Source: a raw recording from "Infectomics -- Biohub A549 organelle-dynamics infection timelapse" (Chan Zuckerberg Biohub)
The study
Live A549 human lung adenocarcinoma cells carrying fluorescent reporters are imaged in 3D over time on Mantis, a combined label-free and light-sheet microscope. Three conditions were filmed with this marker, 81 fields each: uninfected, dengue virus (MOI 5) and Zika virus (MOI 5).

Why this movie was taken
It is one field of many from the uninfected control well (no virus or vehicle added), a reference for the infected wells; it was not chosen for what it shows. Left: fluorescence, green = CAAX-mScarlet (plasma membrane), magenta = H2B-IFP (nucleus). Right: label-free phase of the same field, one plane. 0.260 µm per pixel; 11 frames, 120 min apart, from 5 h to 25 h after the other wells were infected (taking the archive's 'hours post perturbation' as the first frame). Fluorescence is a projection that may not span the cells' whole depth, reduced in size, with gamma 0.7 and fixed contrast; the brightest parts can saturate. Bleaching, drift and focus are not corrected. Two hours between frames can hide fast events or make cells hard to follow. Fields of one well can overlap, so they are not independent replicates.

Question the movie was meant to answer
How do the shape, membrane, nuclei, position and number of uninfected cells behave over these 20 h, if they change at all, as a baseline for the infected wells?

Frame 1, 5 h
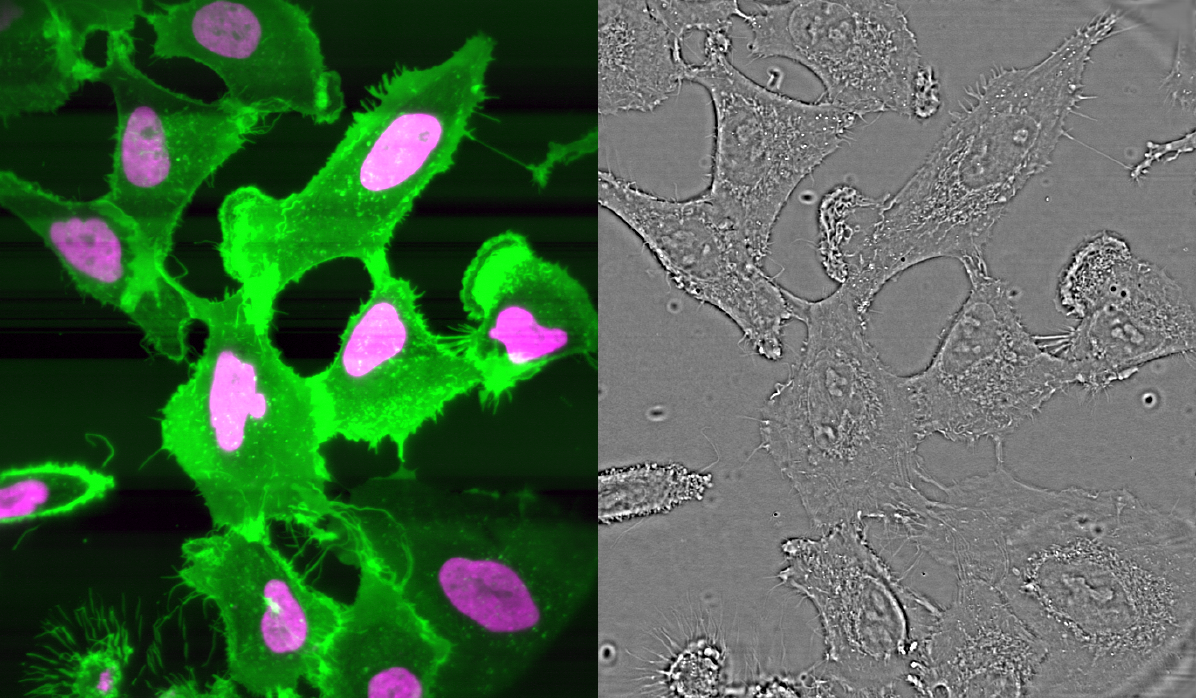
These A549 cells, a lung adenocarcinoma line, are growing as a sparse, loosely connected sheet. In such epithelial-derived cells, Rac-driven actin polymerisation pushes out lamellipodia and ruffles, myosin contraction pulls in the rear, and adhesions to the substrate and to neighbours restrain both, while the cells keep cycling. CAAX-mScarlet, held by a lipid anchor on the inner face of the plasma membrane, reports edges, folds and some internal vesicles; H2B-IFP marks chromatin, so it should reveal division, nuclear deformation or death. With no virus added, the movie tests how much of this changes by itself over 20 h.

At 5 h most cells are well spread and look healthy. Several are polarised, with thick, membrane-rich ruffles at one end that also appear rough in phase, and thin spikes and fibres along other edges, probably filopodia and retraction fibres. Neighbours touch through narrow bridges and broader contacts, leaving open gaps they could migrate into. Most nuclei are smooth interphase ovals with nucleoli visible in phase; the central cell's nucleus is lobed, an irregularity common in cancer lines.

One compact, rounded cell at the lower edge is probably late in mitosis. It has pulled in from a wider footprint, leaving radiating retraction fibres, and its H2B is a dense, irregular clump of about 27 µm², against roughly 200–380 µm² for interphase nuclei, although the projection may miss part of its chromatin. A second rounded body, cut by the field edge, holds its own small H2B spot, and phase suggests a thick bridge between the two, as between sisters after anaphase. Dying cells are a less likely alternative.

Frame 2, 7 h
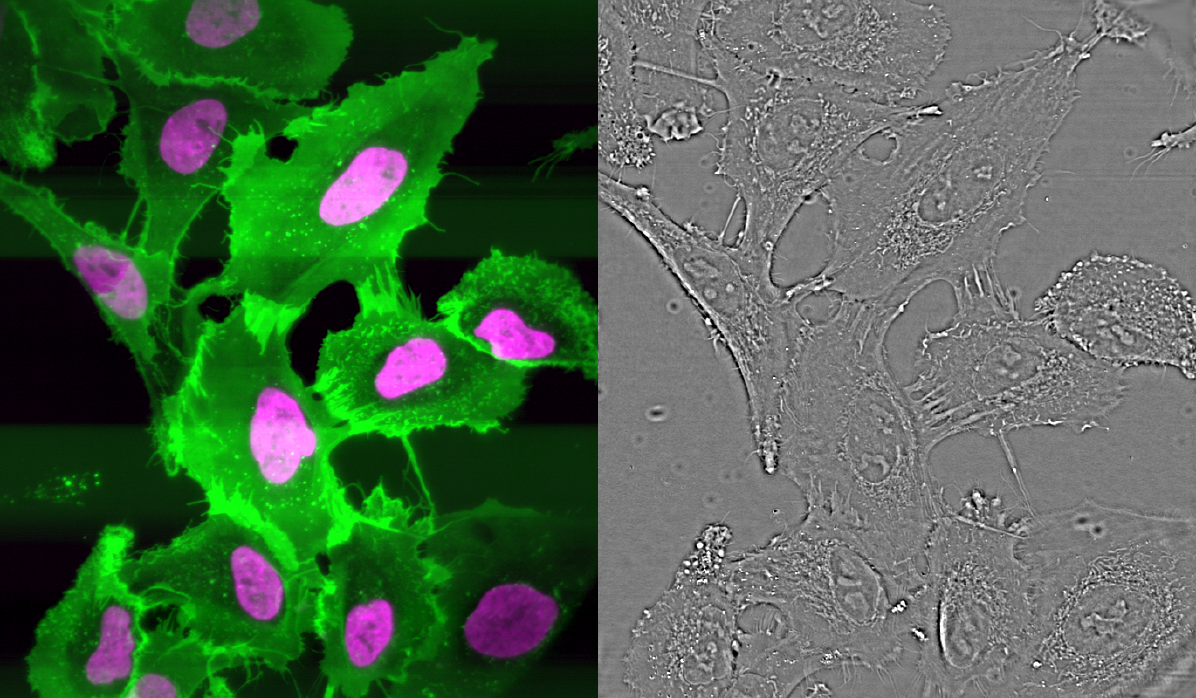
The sheet is remodelling mainly through crawling and spreading: cells trade dorsal ruffles for flat lamellae and rebuild their contacts. The large upper cell has replaced its thick left-hand ruffle with a broad lamella, and the ruffled cell at the right has flattened its ruffle and pressed against its neighbour. Rac-driven actin probably powers both states, with adhesion deciding whether an edge folds back or stays down. Around the central cell, bridges have become comb-like borders of CAAX-rich fingers, probably overlapping protrusions or membrane under tension, and one neighbour trails a thin tail. The central nucleus is smoother but keeps its bulge, so its shape seems partly deformable.

A division at the lower edge has most likely finished. The rounded pair is gone; in its place a spread cell with a kinked nucleus of about 190 µm² lies against a second cell, whose nucleus is cut by the field edge and has similar H2B brightness. Compact chromatin has therefore become interphase nuclei within 2 h. Daughter cells elsewhere re-spread along the retraction fibres left at rounding (PMC7614879), which fits their return to the fibre-ringed ground here. The cell at the left edge has gone, probably by migrating out, leaving membrane puncta on the substrate.

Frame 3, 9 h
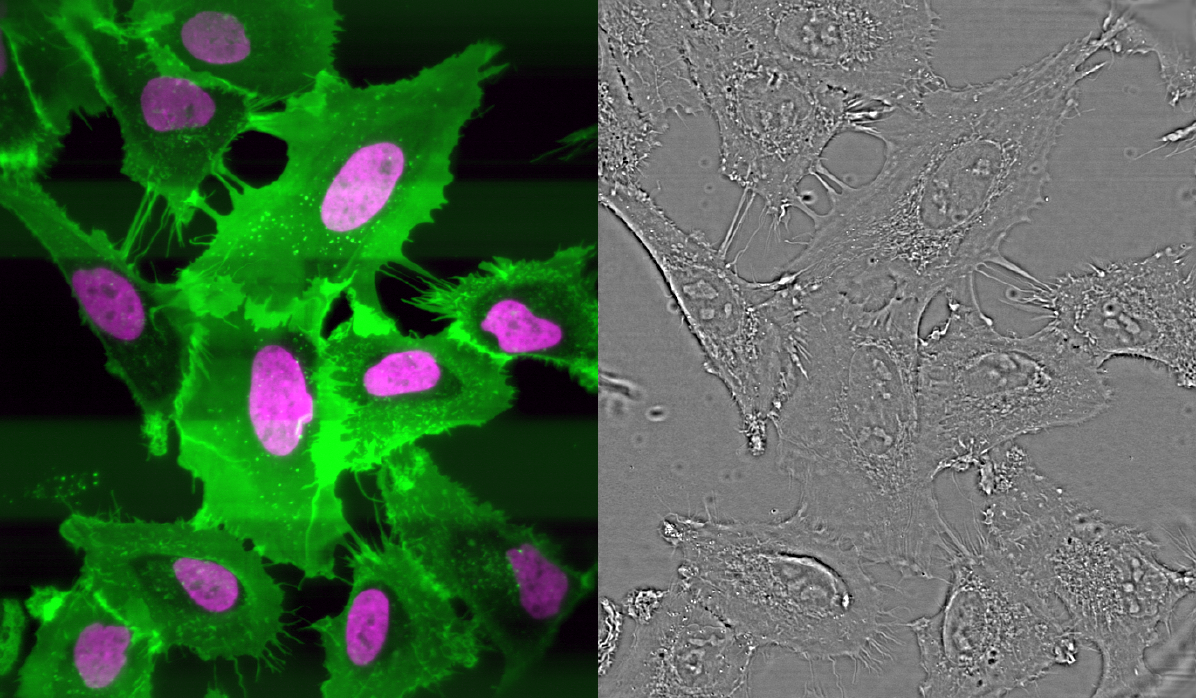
The cells are swapping neighbours, breaking some contacts while building others. The membrane puncta left on the substrate have hardly moved, so the displacements are real crawling rather than stage drift. The upper-middle cell has withdrawn its tail from the elongated left-hand cell and carried its nucleus upward. The long, taut strands still joining them are probably retraction fibres, left where adhesions outlast myosin-driven withdrawal. The lower-left cell has also shifted outward, opening small gaps along its former thick border with the central cell, which has spread a thin lamella toward the space.

Elsewhere contacts tighten: the upper cell's lamella now meets or overlaps the central cell, and a broad CAAX-rich seam joins the central cell to its right-hand neighbour, probably stacked membranes. The large, flat cell at lower right seems to have become narrower and more ruffled.

The central nucleus looks longer but keeps its notch, now lined by CAAX-mScarlet, possibly a membrane fold pressed into it. I see no mitosis or death.

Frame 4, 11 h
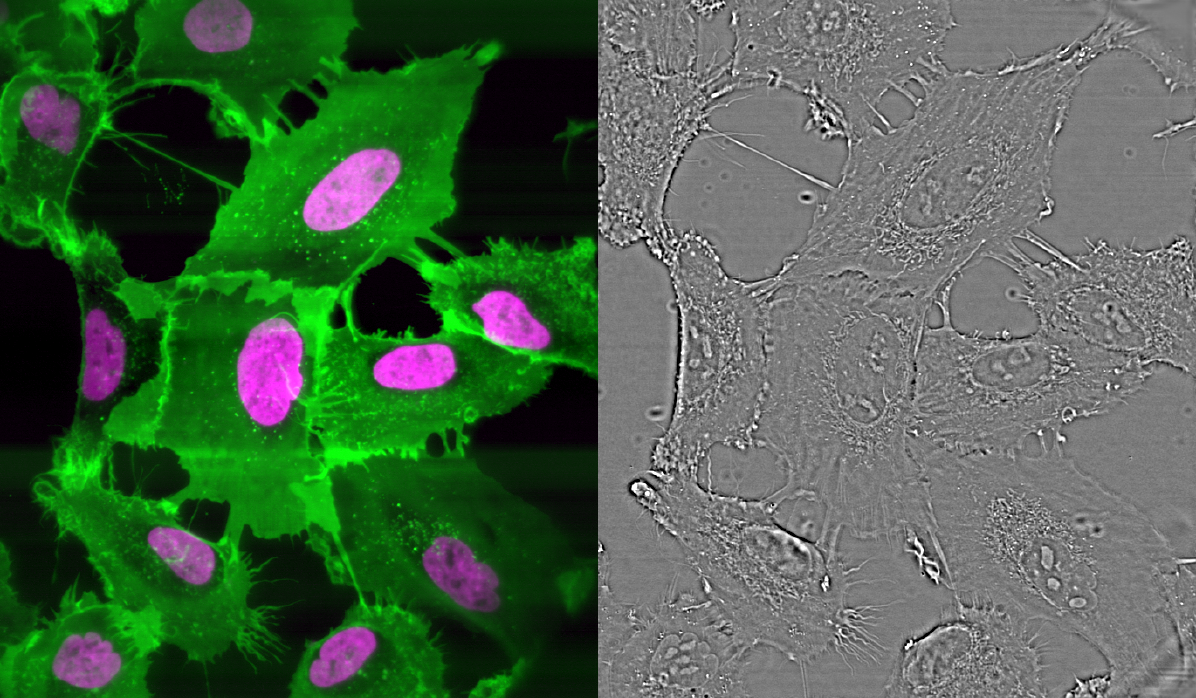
The sheet is still rearranging by traction, and now closes gaps on one side while opening them on another. The upper-middle cell has probably crawled to the left edge: the ground its tail covered holds only CAAX-mScarlet puncta, and a long strand still ties the left-edge cell to the large upper cell. A cell entering from outside could be mistaken for it. The elongated left-hand cell now has a smooth, concave free edge slung between two anchored ends, as expected when cortical contraction pulls between fixed adhesions; its nucleus lies flattened against it, and its inner side overlaps the central cell.

The lower-left cell has moved up toward it, trailing branched retraction fibres. The lower-right cell has re-spread inward into a broad, flat lamella, so its earlier narrowing was reversible.

The central nucleus is smoother and only slightly less elongated, and it now covers about 375 µm², up from about 265 µm² at 5 h, as expected when a spreading cell flattens its nucleus. The CAAX line now crosses it and continues toward the right-hand neighbour's fibres. H2B is no dimmer beneath the line, which favours an overlying protrusion or shallow fold over a deep groove, though the projection cannot prove it. I see no mitosis or death.

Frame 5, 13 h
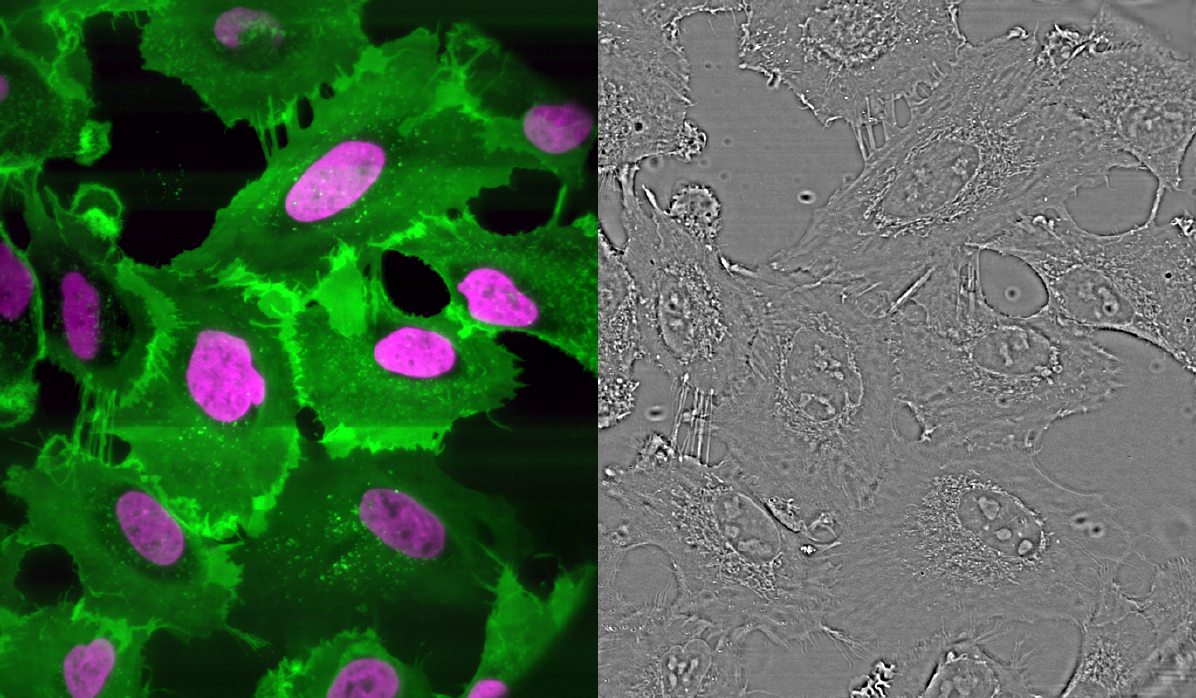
The sheet is filling its gaps by immigration and spreading, not by division that I can see. Three nuclei appear at the margins: one at upper right, one at the left edge and one at the bottom. The upper cell sends a broad lamella toward the upper-right arrival and overlaps its edge. The two right-hand cells also advance, shrinking the hole they share with the upper cell, and a CAAX-rich patch there suggests stacked lamellae. Rac-driven protrusion that is tolerated beneath or over neighbours would explain this.

On the left, traction opens space instead. The left-edge cell is leaving and its long strand is gone, while the elongated cell has lost its smooth concave edge and now raises a thick ruffle. Parallel strands tie it to the lower-left cell, probably retraction fibres. The lower-left cell has replaced its branched fibres with a lamella.

The central nucleus has moved left and lost its CAAX line but kept its lobe, so that line was probably transient membrane, not the cause of the lobe. I see no mitosis or death.

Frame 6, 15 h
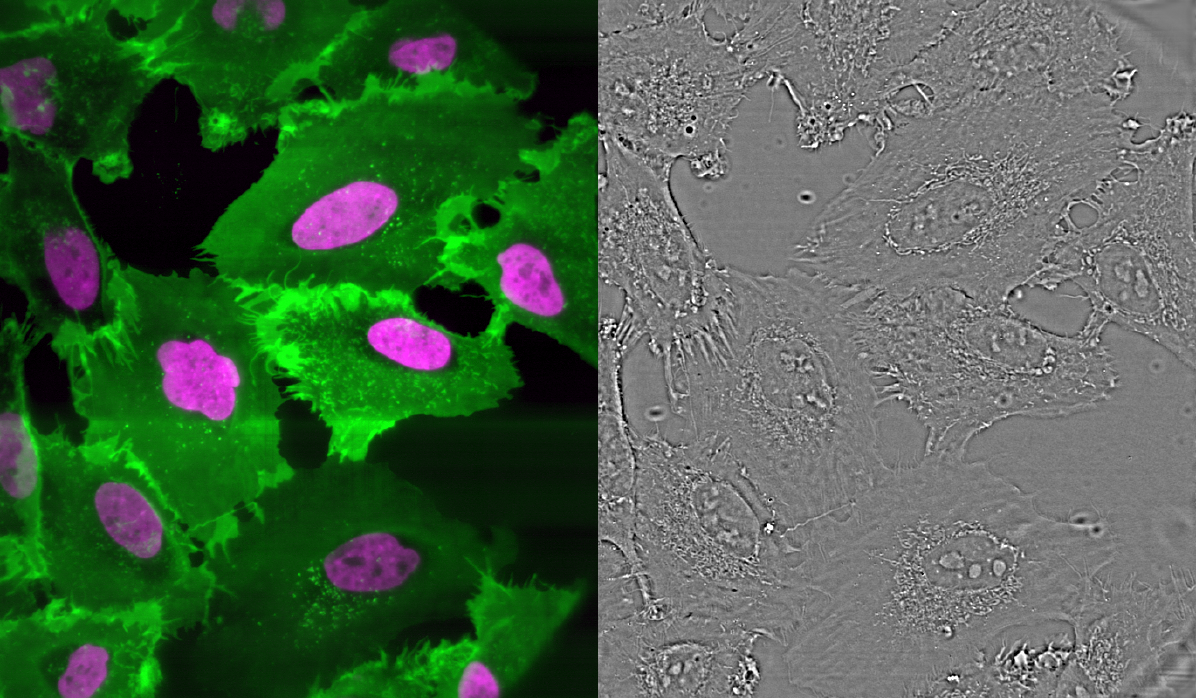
The sheet keeps exchanging contacts, and contraction now dominates in the cell to the right of the central cell. That cell has drawn in its left border, turning the shared seam into thick ruffles and spikes, probably retraction fibres, while its broad lower lamella has narrowed to a tail and the gap beside it has widened. Short CAAX-rich structures cover its surface, plausibly microvilli or small folds taking up membrane as the footprint shrinks.

Above it, the upper cell and right-hand neighbour have closed most of the gap between them, leaving small holes in overlapping lamellae. The upper-right arrival has probably crawled along the upper cell's far border, though its nucleus could belong to another cell. The elongated cell has regained a smooth concave edge, so its ruffled and taut states are interchangeable.

The central nucleus is more lobed without a CAAX line, further weakening the membrane-fold explanation. One bottom nucleus has left view, while others shift at the left margin; I see no mitosis or death.

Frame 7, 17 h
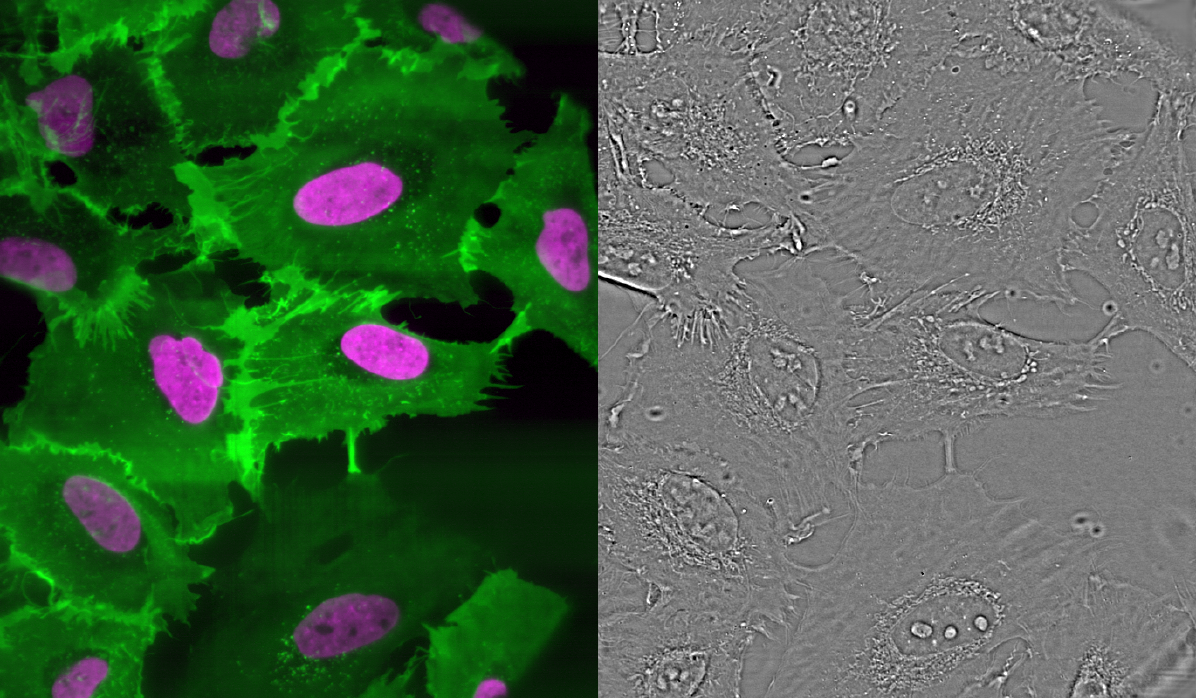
The sheet is now closing up on the left: cells from the upper margin have spread across the large gap and met the upper cell's advancing lamella. CAAX-rich borders outline their new contacts, with only small holes remaining, probably because protrusion slows or folds where cells meet. The elongated cell has lost its taut concave edge again; its nucleus, if it is the same one, has turned and moved to the left margin.

The cell right of the centre has reversed its contraction. It has flattened and spread back against the central cell, and its short surface structures have thinned out by about a quarter, consistent with a membrane reserve: in neutrophils, surface wrinkles supply membrane for spreading (PMC5575107). Long parallel CAAX ridges now cross it, plausibly membrane folds along tension. Its tail has thinned to a strand tethered below, and its right edge carries retraction fibres.

A CAAX line again crosses the central, lobed nucleus, running between two clefts in its outline and on to the right-hand border. H2B is not dimmer along it, so a protrusion or membrane resting in a shallow cleft is as likely as a fold pressed into the nucleus. I see no mitosis or death.

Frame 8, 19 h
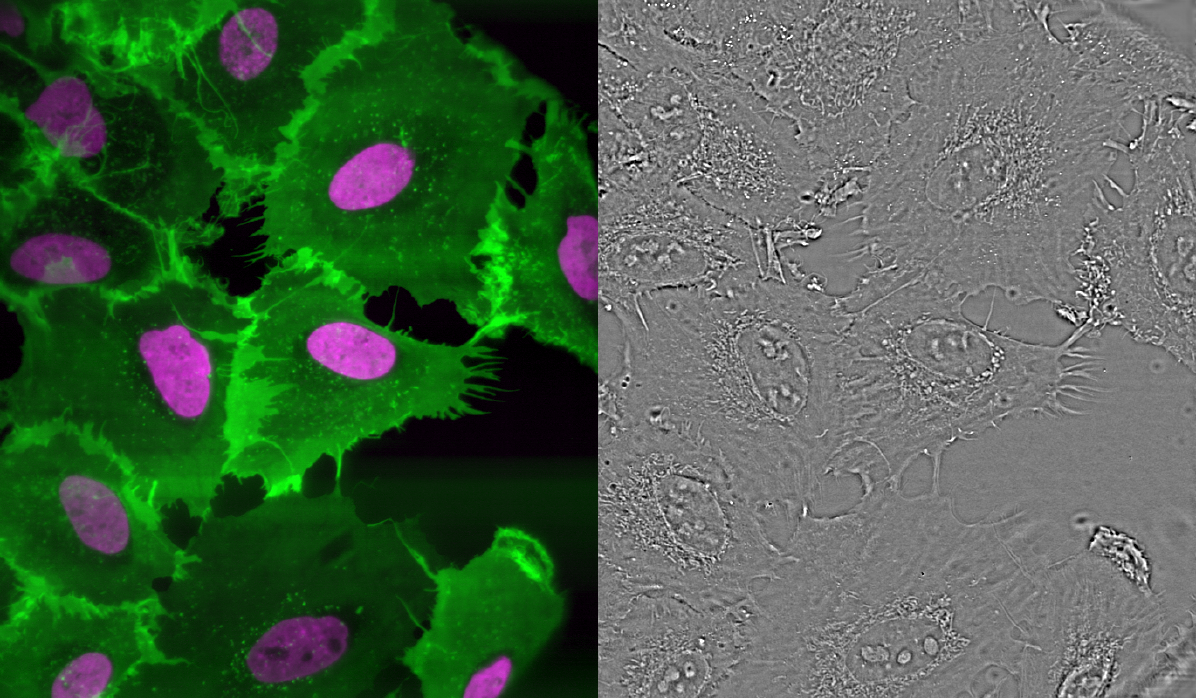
The cell right of the centre is polarising toward its neighbours, probably by lamellar protrusion on the left coupled to rear contraction. It has spread left and downward, its nucleus has moved about 9 µm to the left, and its right end has narrowed, leaving a fan of tapered strands, most likely retraction fibres. Its long ridges have largely given way to an even, CAAX-rich band with a serrated edge along the central cell, as stacked lamellae would produce; the ridges may therefore have been overlapping fingers rather than the tension folds I proposed.

The upper cell has shifted up and right, its nucleus turning slightly. Its withdrawn left edge bristles with thin fibres and partly reopens the contact formed at 17 h, while CAAX-rich membrane thickens its border with the right-hand cell. In the lower-right corner, the smaller cell that arrived from the bottom margin has raised a ruffle facing open substrate, also rough in phase; the large, flat cell beside it is the earlier lower-right cell.

The central nucleus keeps its notch as the CAAX line fades again, so that membrane line is transient. At the upper margin, one nucleus has unusually coarse chromatin and no distinct nucleoli in phase, as in late G2 or prophase, though organelles lying over it could hide nucleoli. I see no rounded mitotic cell or death.

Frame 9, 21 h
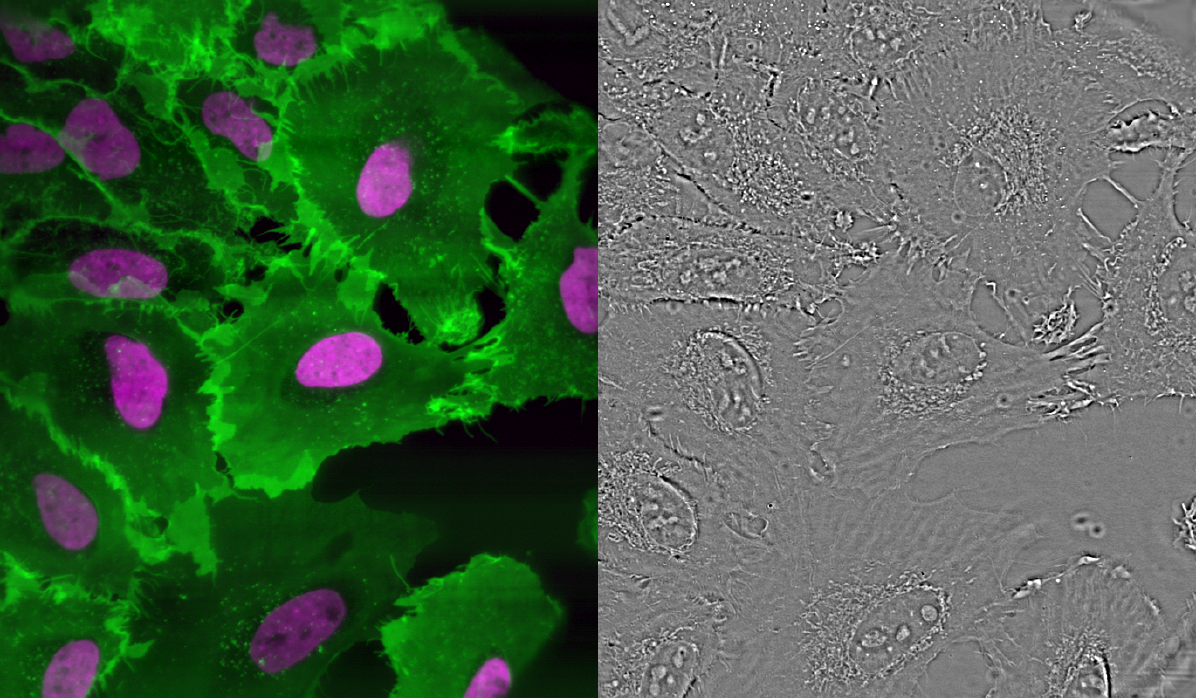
The sheet closes up around the cell right of the centre, probably because protruding lamellae slide over or under their neighbours, while a cell at the upper margin has probably divided. The cell right of the centre keeps spreading left and down, with its nucleus shifting and turning. It now meets the lower cell along a CAAX-rich margin, sealing most of the small holes between them. Its right-hand fan has scarcely withdrawn, while the right-hand cell has advanced to overlap it, so trailing fibres can become a contact.

The upper cell has pushed down and left, nearly closing the gap it reopened by 19 h and raising a tufted ruffle near the fan. Its thick border with the right-hand cell has pulled apart into taut strands, probably retraction fibres. The cell in the lower-right corner has flattened its ruffle into a broad lamella.

At the upper margin, one coarse-textured nucleus of about 225 µm² has been replaced by two smaller ones, about 200 and 150 µm², with similar brightness and texture and clear nucleoli. Each lies in its own CAAX-bordered territory where the single cell had been. A faint H2B body now touches the lower nucleus, possibly a micronucleus, which forms at mitotic exit from missegregated chromosomes or fragments (PMC6505630). No mitotic figure was caught, so a second cell arriving from above remains possible. Other nuclei entering at the upper left point to immigration. The central nucleus moves left, still notched. I see no death.

